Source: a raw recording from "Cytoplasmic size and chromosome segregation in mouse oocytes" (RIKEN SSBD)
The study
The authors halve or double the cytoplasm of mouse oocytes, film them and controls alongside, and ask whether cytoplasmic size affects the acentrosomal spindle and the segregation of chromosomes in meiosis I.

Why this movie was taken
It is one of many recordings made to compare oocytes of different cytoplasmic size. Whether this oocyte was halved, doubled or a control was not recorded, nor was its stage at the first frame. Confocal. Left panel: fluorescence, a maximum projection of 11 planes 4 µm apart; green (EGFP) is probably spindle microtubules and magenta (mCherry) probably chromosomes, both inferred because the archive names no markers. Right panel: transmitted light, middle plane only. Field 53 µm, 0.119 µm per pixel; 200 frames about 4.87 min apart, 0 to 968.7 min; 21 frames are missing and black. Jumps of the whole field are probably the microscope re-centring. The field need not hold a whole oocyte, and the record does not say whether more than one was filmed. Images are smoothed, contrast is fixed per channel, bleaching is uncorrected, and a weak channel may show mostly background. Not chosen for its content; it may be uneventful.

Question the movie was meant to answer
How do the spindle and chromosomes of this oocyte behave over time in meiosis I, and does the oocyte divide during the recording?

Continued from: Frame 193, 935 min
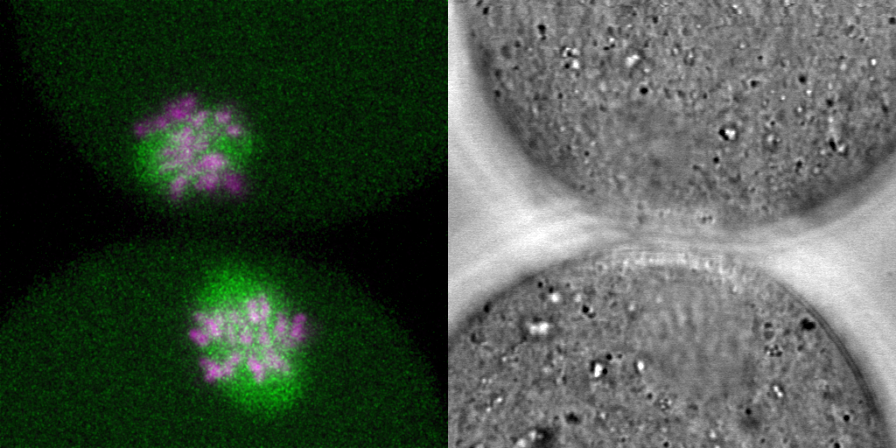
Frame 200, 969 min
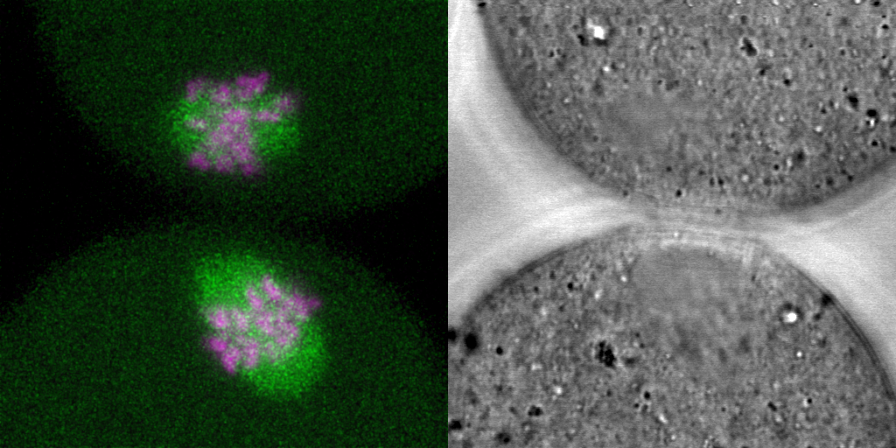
Both oocytes hold undivided bipolar spindles through the end of the recording. The neighbour's chromosomes drew from a broad array into a compact belt by 949 min, seen again at 964 min at about 14 by 8 µm, across a spindle that lengthened in projection to about 22 µm, with no chromosome clearly left on either half-spindle. The belt widened again within 5 min, too fast for lost alignment, so tilt again explains the change. Most of its chromosomes are evidently aligned, which weakens gross misalignment as the cause of its hold over more than 300 min; subtler attachment errors in meiosis I or metaphase II arrest both remain possible.

The upper, divided oocyte's chromosomes appeared as scattered clumps on a round spindle at 964 min, then crossed between two microtubule caps at 969 min. Its spindle shifted roughly 8 µm relative to the neighbour's in that step, supporting oocyte rolling.

This oocyte provides the only division seen. About 450 min after anaphase I it still holds a condensed, undivided chromosome set on a short spindle beneath the cortex, as expected of metaphase II arrest, in which a mouse oocyte waits for fertilisation.

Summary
A mouse oocyte without centrosomes builds its spindle around its chromosomes, aligns the bivalents, and discards half the homologues into a polar body. Here the nucleolus vanished and chromatin condensed by 19 min, consistent with nuclear envelope breakdown. The presumed microtubule marker rose beside the chromosomes from 34 min and formed a distinct mass by 44 min. The spindle became rounded, then showed a clear bipolar axis and a chromosome belt by 248 min. Displaced bivalents appeared repeatedly until 438 min, one straying to a spindle pole at 277 min and returning by 316 min, so attachment correction was probably continuing, while apparent scattering of the whole belt was probably tilt. The spindle lay deepest in the oocyte at about 340–390 min and near the cortex by about 450 min. Anaphase I began between 516 and 521 min, the polar body was protruding by 531 min, a furrow was visible by 545 min, and the central spindle had thinned to a thread by 613 min and was lost by 628 min. The retained chromosomes stayed condensed, with microtubules among them by 638–643 min, and the same oocyte carried a meiosis II spindle when it came back into view at 828 min, undivided until 969 min. A neighbour, whose spindle was in view from 638 min, also kept a bipolar spindle without anaphase to the end.

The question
The movie answers the question largely. The oocyte divides: a belt at 516 min, two chromosome sets at 521 min, a protruding polar body at 531 min and furrowing at 545 min, about 8.4 h after the nucleolus vanished. Its spindle is short and blunt-poled (about 20 by 15 µm at 316 min), and its chromosomes align slowly, with single bivalents still off the belt at 438 min. No persistent laggard was seen, but overlapping chromosomes in projection prevent counting, so accurate segregation is not shown. It then builds a smaller meiosis II spindle (about 17 by 10 µm from the side) and probably arrests in metaphase II. The neighbour did not divide while visible, and its stage is unknown. Cytoplasmic size was not recorded, but this oocyte's outline fits a circle about 59 µm across, against about 71 and 79 µm for two other oocytes of the same set, so it has roughly half their volume. It may be a halved oocyte, and its spindle is also the smaller. One such comparison cannot show a size effect.

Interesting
First, the spindle formed off-centre, drifted inward and then moved out. In projection the chromosomes lay about 15 µm from the oocyte's centre at nuclear envelope breakdown, 5–6 µm at 340–390 min and 14–17 µm by 448–477 min, about an hour before anaphase. This looks like centring followed by actin-driven migration. Confidence is moderate to low, because the oocyte rolled and depth was not followed. Whole-cell 3D tracking with and without actin inhibition would test it.

Second, a bivalent lay about 5 µm off the belt at 438 min, yet anaphase began about 80 min later. Either it congressed, or the checkpoint tolerated residual misalignment; its response to a few misaligned bivalents is weak in mouse oocytes [PMC3898714]. The displacement is fairly secure; its fate is not. Kinetochore and Mad2 imaging, with Mps1 inhibition, could separate these.

Third, the neighbour's spindle (about 21 by 12 µm) stayed undivided beneath the cortex for over 300 min. It is larger than the divided oocyte's meiosis II spindle beside it, which favours a delayed meiosis I, but its long rest parallel to the cortex would suit metaphase II arrest. Confidence is low, since marker levels and cell size may differ. Polar body counts and chromosome spreads would resolve it.

